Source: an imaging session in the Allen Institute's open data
# Fast gratings turn down most inhibitory cells in upper visual cortex, while a few deeper cells ramp up

A strong visual stimulus is expected to recruit inhibition. In this patch of one mouse's primary visual cortex, most inhibitory neurons did the opposite. They were busy while the screen was plain grey, quieter when a high-contrast grating drifted across it, and quietest when the grating drifted fast. Even cells that slow gratings excited mostly lost that response at speed. A handful of deeper cells went the other way, climbing for as long as a fast grating lasted.

The end of a grating held a second surprise. In the resting mouse, the deep suppression caused by fast gratings began to lift almost at once, whereas the milder suppression caused by slow gratings lingered. How far these cells are pushed down and how long they stay down may be set by different processes.

## The cells and the experiment

Cortical inhibitory neurons fall into a few families. Parvalbumin (PV) cells inhibit the cell bodies of excitatory neurons, and somatostatin (SST) cells inhibit their dendrites as well as other inhibitory cells. Cells expressing vasoactive intestinal peptide (VIP) mainly inhibit SST cells. Smaller families, including the Lamp5 and Sncg cells, are concentrated near the surface.

In this six-month-old male mouse, the calcium indicator jGCaMP8s was targeted to all inhibitory families at once. The recording therefore samples inhibition broadly, but it cannot name any cell's family and shows no excitatory cells. It covers 536 cell bodies in eight planes, each 400 µm square, from 36 to 312 µm deep: layer 1 to about the bottom of layer 2/3. Each plane was imaged 10.6 times a second.

The mouse belonged to a learning study, but in this hour it only watched, free to run on a disc. It saw 1,091 gratings of broad stripes (0.04 cycles per degree) drifting in eight directions, each for 2 seconds with 1 second of grey between. On 29 blank trials no grating came. One kind of block varied contrast from 5 to 80% at a drift rate of 1 Hz. The other varied drift rate from 1 to 15 Hz at 80% contrast, called "strong" below. Both were repeated after six minutes of grey screen. The logged stimulus times ran 20 seconds ahead of the cells' responses and were corrected, and each grating's settings were inferred from its code number and checked against the responses.

Activity is given as ΔF/F, the percentage by which a cell's fluorescence exceeds its own baseline, and differences are given in points. Unless stated otherwise, values describe the last second of a grating with the mouse still. Counts of significantly affected cells allow for running.

## Most inhibitory cells are busier on grey than during strong gratings

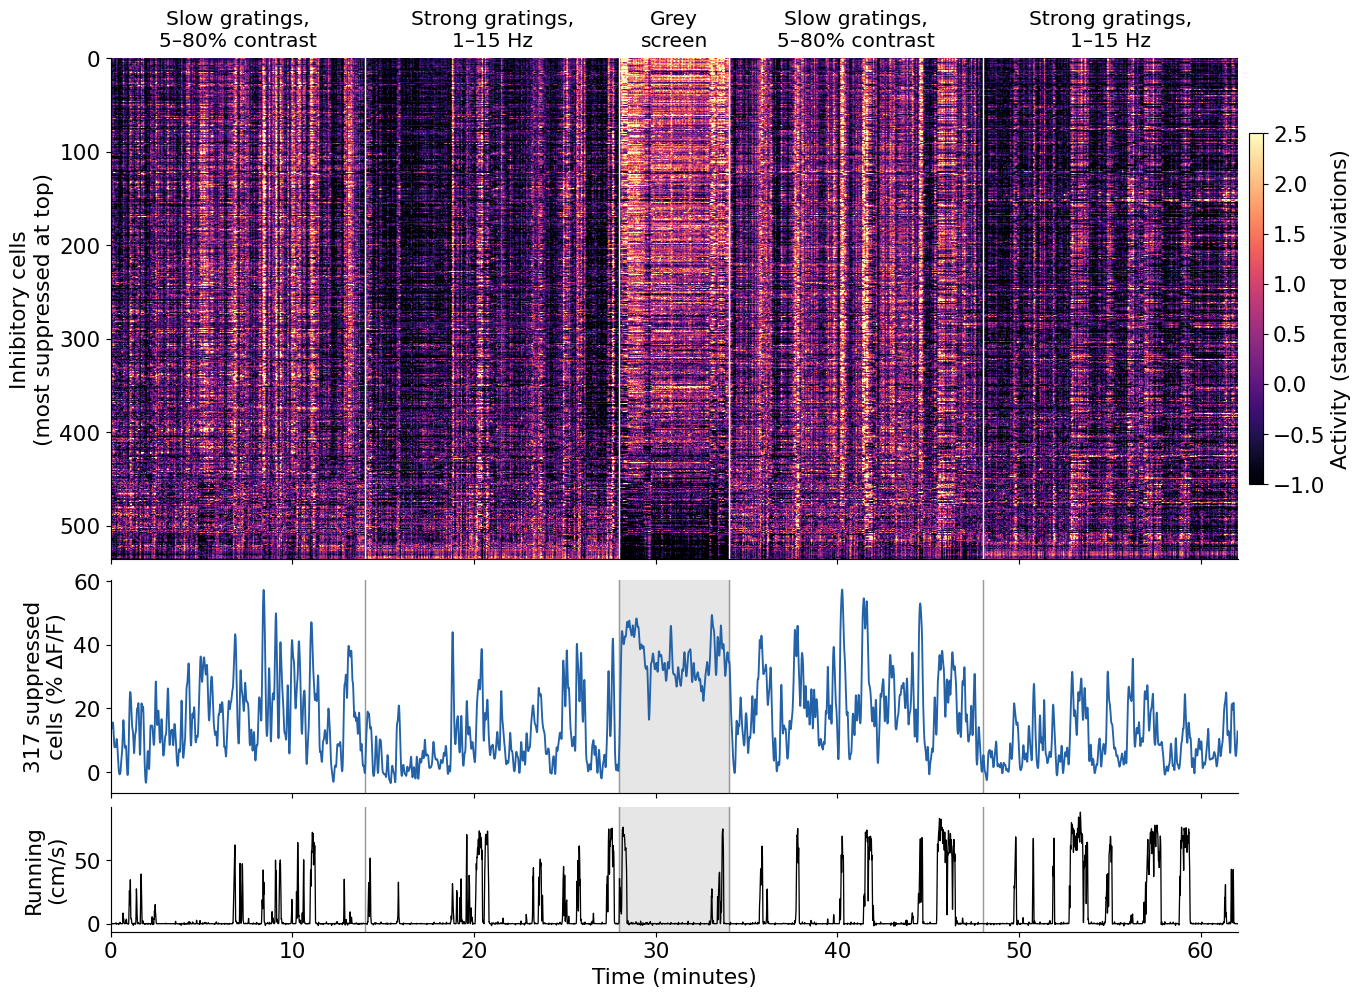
The grey interval stands out as a bright band across the population. Compared with the interleaved blank trials, strong gratings, pooled over drift rates, suppressed 317 cells (59%) and excited 86 (16%). With trial labels shuffled, 95% of shuffles gave 14 or fewer affected cells. The figure of 59% is cautious: measured against the moment before each grating, 453 cells fell.

The suppressed cells averaged 34% ΔF/F on the long grey screen. This was a sustained state, with a level of 45% in the first minute and between 29 and 35% in each later minute. At 1 Hz their activity fell with contrast, from about 26% at the faintest grating to 13% at a contrast of 20%, and levelled off near 7% at the two highest contrasts. They made up 46 to 69% of every plane. Excited cells were commoner in the three deepest planes than above them (23% against 12%).

Gratings can dim fluorescence simply by changing blood flow (Yogesh et al., 2025, eLife), but that explains these results poorly. Suppression began within about 0.2 seconds, too soon for a typical vascular response. The excited cells brightened although they typically lay only 33 µm from a suppressed cell. Nor did the suppression come from the glow of the surrounding axons and dendrites, the neuropil, which also dimmed. The count rose to 350 without neuropil correction and fell by only about 6% with all of that glow subtracted. Excitation was more fragile, with about 50 cells showing it without correction.

Other work shows that VIP cells are suppressed by high-contrast gratings while SST cells are driven by them (Millman et al., 2020, eLife), so inhibition from SST cells may account for part of this. The extent is unexpected, however. In a survey of molecularly identified inhibitory cells at similar depths, only the Sncg family was uniformly suppressed and the others were mainly excited (Bugeon et al., 2022, Nature). That survey used finer gratings, at most 60 degrees wide and shown for half a second. Longer and probably larger gratings may recruit a suppression that spreads across families.

## Speed deepens the suppression and removes most of the excitation

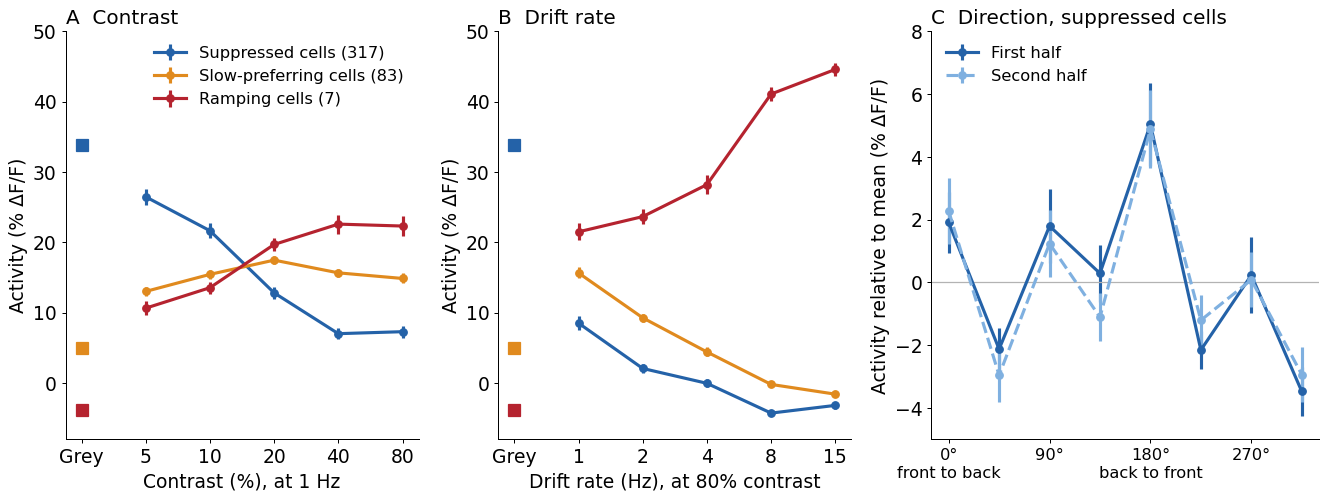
Contrast had reached its limit by 40% (panel A), yet faster drift pushed the same cells much further (panel B). The suppressed cells fell from about 8% ΔF/F at 1 Hz to 2% at 2 Hz, zero at 4 Hz, and about −4% at 8 to 15 Hz, slightly below their usual baseline. Across the whole population, 443 cells (83%) were less active during fast gratings (8 to 15 Hz) than during slow ones (1 Hz), and 41 were more active. Each cell's preference repeated between the two halves of the session, with a correlation of 0.91.

Slow, strong gratings excited 108 cells, and only 50 of these were still excited by fast ones (about half as many without neuropil correction). Eighty-three of the 108 significantly preferred slow drift. These slow-preferring cells were sensitive to faint patterns, rising from 5% ΔF/F on grey to 13% at the lowest contrast and peaking at a contrast of only 20%. A strong slow grating held them near 16%, but a fast one left them at −1%.

The fast gratings moved at 200 to 375 degrees per second, and one might suppose that the cortex barely registered them. In that case the cells would have drifted back toward their grey-screen activity. The suppressed majority instead moved further from it than under any other stimulus, so fast motion is a powerful input to this circuit. Drowsiness is an unlikely cause, because the rates were randomly interleaved and the ordering held during running: 25% ΔF/F for slow gratings against 10% for fast ones.

A plausible explanation is that gratings supply both excitation and suppression, and that the excitation fades first as speed rises. Fast gratings would then expose the suppression alone. That suppression could be direct inhibition, or a loss of drive from neighbouring excitatory cells that have themselves been inhibited.

## Back-to-front motion suppresses least

The suppressed cells shared a bias for direction (panel C above). With gratings of 40 to 80% contrast at 1 to 4 Hz, their activity was 1 to 5% ΔF/F for the four oblique directions and 6 to 7% for upward, downward and front-to-back motion. For back-to-front motion it was 10%. That direction was the least suppressive for 186 of the 317 cells; because the cells fluctuate together, about 105 would typically share a direction by chance. The zigzag profile was similar in the two halves of the session, and fewer than one shuffle in a thousand produced such a peak in average activity. The mouse was no more likely to start moving for that direction. At 8 to 15 Hz the bias vanished, though the cells may by then have been too quiet to show it.

The slow-preferring cells leaned the opposite way. At 5 to 10% contrast they reached 21% ΔF/F for front-to-back motion against 14% for the other directions. It was the best direction for 44 of the 83, and the bias held in both halves of the session. VIP cells are known to prefer faint front-to-back motion (Millman et al., 2020), but unlike typical VIP cells these were also excited at high contrast. The suppressed cells showed no consistent preference of this kind.

The zigzag fits the idea of an excitation that survives only at lower speeds, if that excitation favours horizontal and vertical motion. Eye movements offer another explanation for its peak. The reflex that makes the eyes follow a moving scene is served by brainstem cells that prefer back-to-front motion (Liu et al., 2023, Nature Communications). If the eye followed those gratings, they would slip more slowly over the retina and so suppress less. No eye record is available to test this guess, and the direction names assume the Allen Institute's usual convention.

## Seven deeper cells keep climbing through fast gratings

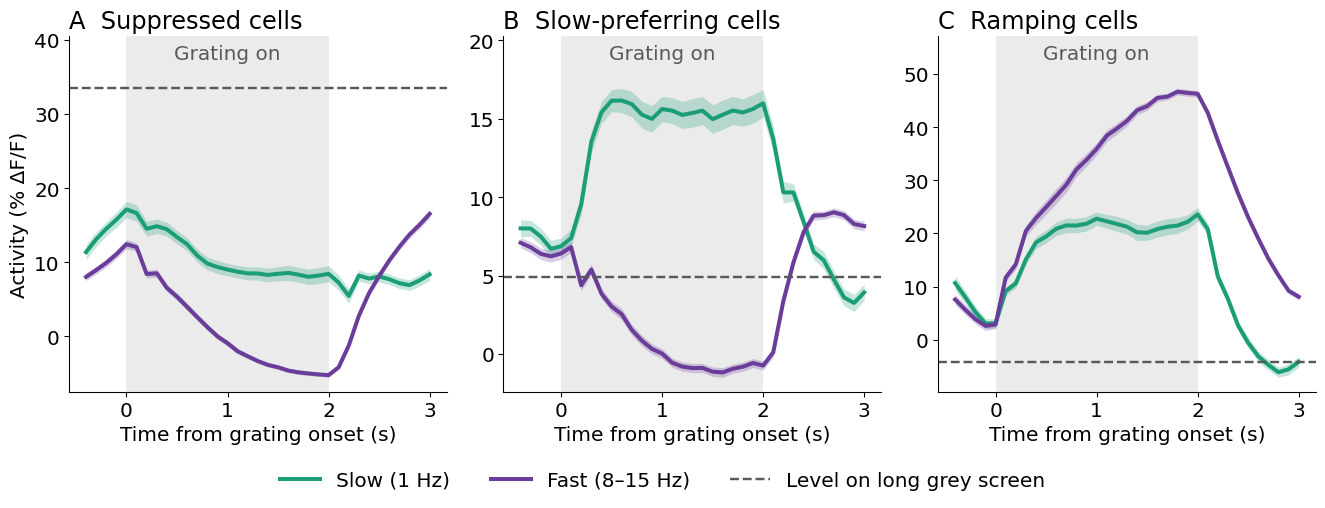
Against the general decline, seven cells stood out (panel C). They sat near baseline on grey, grew more active with contrast, and responded twice as strongly at 15 Hz as at 1 Hz (45% against 22% ΔF/F). All seven lay between 196 and 312 µm deep, a range that held half of the recorded cells, and four were in the plane at 236 µm. Each preferred fast gratings in both halves of the session. Direction mattered little to them: the weakest direction gave 58 to 93% of the response to the best.

Their time course depended on speed. A slow grating brought them to half of their peak in about a quarter of a second, and then to a plateau. A 15 Hz grating raised them by 21 points after half a second, 33 after one second and 44 after two. The quick plateau at 1 Hz argues that the ramp is more than a sluggish indicator.

Seven is a minimum. Twenty-one cells were both excited by fast gratings and preferred them, but only nine of these passed without neuropil correction, which can inflate a response when the surroundings dim. Two of the nine responded only late in the grating.

The ramping cells resemble SST cells, which favour large, high-contrast stimuli and whose excitatory inputs strengthen with repeated use (Stachniak et al., 2023, Journal of Neuroscience). Since SST cells inhibit other inhibitory cells, it is tempting to make these few the source of the suppression. The evidence is weak. The seven fluctuated together across repeats of the same fast grating, with a median pairwise correlation of 0.53. When they were more active, the suppressed cells were somewhat less so (correlation −0.26). But this link shrank to a non-significant −0.15 without neuropil correction, and it disappeared when all 21 candidates were pooled. Their identity and their causal role both remain guesses.

## Slow gratings leave the longer trace

When a fast grating ended, the suppressed cells shot up from −5% to 17% ΔF/F within one second, half of their level on the long grey screen (panel A above). When a slow grating ended, they dipped briefly and then stayed where they were, at 8 to 9%. The two curves crossed about half a second after the screen turned grey, even though the slow trials had started about 5 points higher. The stimulus that had suppressed the cells more therefore left them more active. This held only at rest: during running, the cells were near 23% one second after either kind of grating.

In all, 296 cells (55%) showed the reversal. Of 243 cells that showed it in the first half of the session, 235 had the same pattern of signs in the second. Its extent depends on how much neuropil is subtracted, ranging from 444 cells with none to 186 with all of it. The neuropil, which here consists of inhibitory fibres, reversed within 0.2 seconds. The difference carried into the next grating, fading from 7 or 8 points at its start to 2 or 3 in its last second.

Slow calcium clearance cannot easily explain the lingering, because the same cells could change quickly, and a cell that resumes firing brightens promptly. Continued inhibition from the two excited groups does not fit either. Half a second after a slow grating, both were back near their grey-screen levels, yet the majority stayed down. Half a second after a fast grating, the ramping cells still had about half of their signal, yet the majority were well into recovery.

One guess is adaptation. If slow gratings drive excitatory cells or their thalamic inputs hard, those cells may be left briefly less excitable, depriving inhibitory cells of their background drive. Fast gratings would hold the network down without tiring it, so it could spring back. A retinal afterimage of the slow stripes, slow inhibition acting through GABA-B receptors, or delayed dimming by blood flow could also contribute.

No long-lasting effect of the surrounding block was evident. The strong 1 Hz grating appeared in both kinds of block, and it left the suppressed cells at much the same level in each (7.3% and 8.5% ΔF/F).

## Running splits the cells on grey but raises nearly all during strong gratings

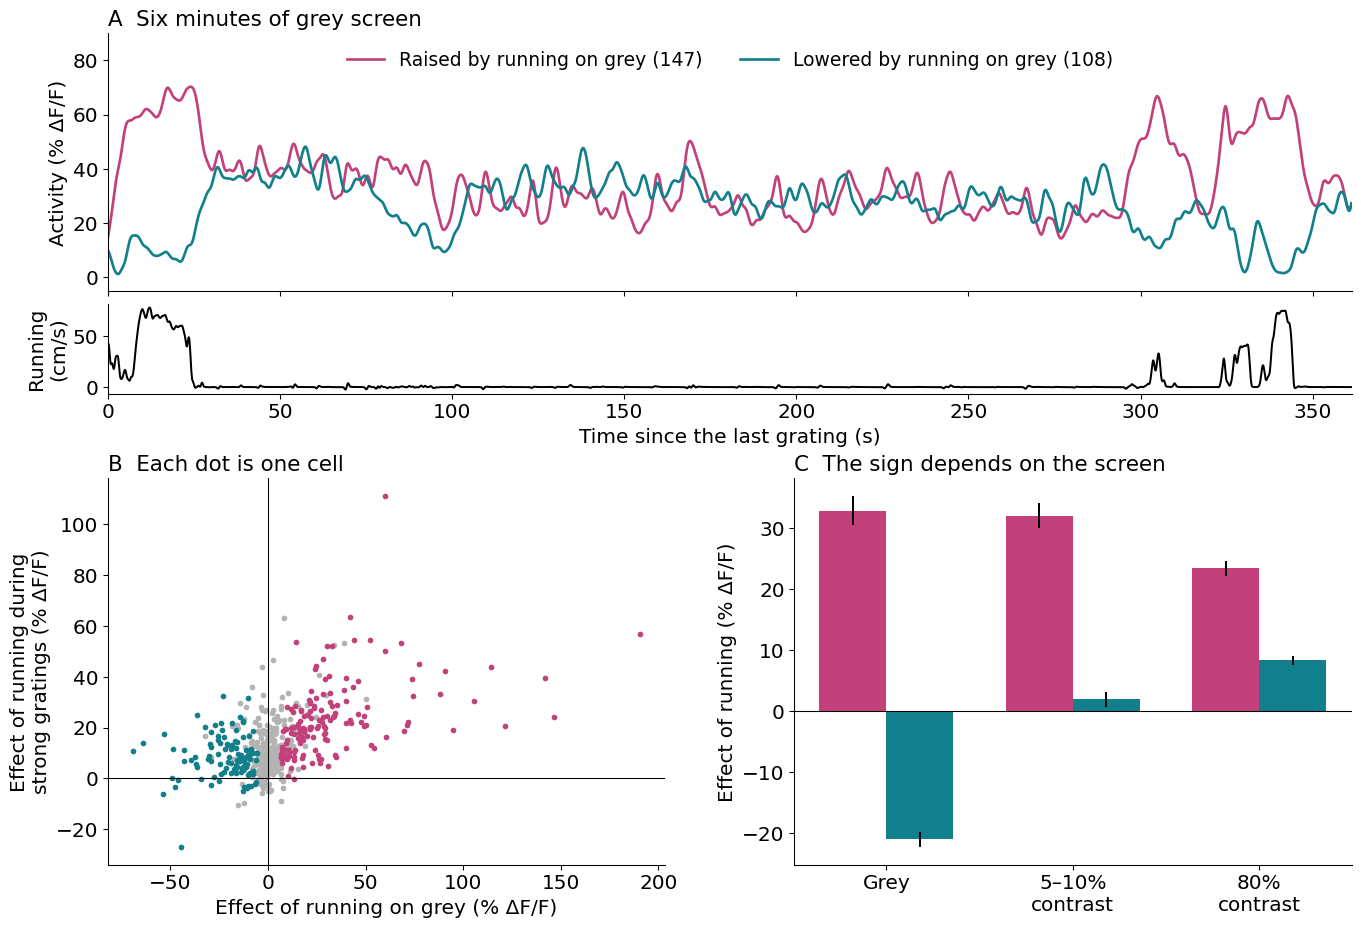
The mouse ran for 18% of the session, at a median of 49 cm per second. During strong gratings, running raised the activity of 475 cells (89%) and lowered that of 21. The average change was a gain of 14 points.

On grey the population divided. The mouse ran near the start and again near the end of the grey interval. In both episodes 147 cells rose by more than 5 points, and 108 fell by more than 5 points. Only 43 showed changes of that size in opposite directions. The first group went from 29% to 62% ΔF/F, and the second from 31% to 10%. The two groups were thus equally active at rest and far apart during running. These episodes held only 42 seconds of running, but the blank trials showed the same split: running raised the first group by about 26 points and lowered the second by 14.

The cells that running lowered on grey changed sign with the stimulus. Running barely affected them during faint gratings (a gain of 2 points) and raised them during strong ones (8 points), significantly so in 85 of the 108. The other group was raised under every condition. Movement of the brain out of focus should not reverse with what is on the screen, so it is an unlikely explanation.

Running is known to affect inhibitory cells differently in darkness and during visual stimulation (Pakan et al., 2016, eLife), and inhibitory subtypes differ in whether alert states raise or lower their activity (Bugeon et al., 2022). The consistently raised cells probably include VIP cells. The others may receive two opposing influences: inhibition linked to arousal, which dominates on grey, and amplified visual drive, which dominates during gratings. They also fell to 16% ΔF/F during an 18-second spell when the disc only jiggled, about 90 seconds into the grey interval. That hints that their suppression follows the animal's state more than its speed, though without a pupil record arousal and locomotion cannot be separated.

## What this patch of cortex suggests

In this session, strong stimuli changed which inhibitory cells were active. A grey screen supported steady activity in a broad majority. Slow gratings shifted activity to about a fifth of the cells, and fast gratings narrowed the excited set to a tenth or fewer, with a few deeper cells responding most strongly.

Whether excitatory neurons received less inhibition as a result is unknown. A few cells with widespread axons could outweigh many quiet ones, and calcium imaging reports the spikes of fast-firing PV cells poorly. Cells seen in two planes did not appear to inflate the counts, since overlapping cells were little more correlated than other neighbours. Still, these are hundreds of cells sharing one small circuit in one mouse. The most useful next step would be to identify the ramping cells molecularly and silence them, to learn whether fast gratings still turn the others down.

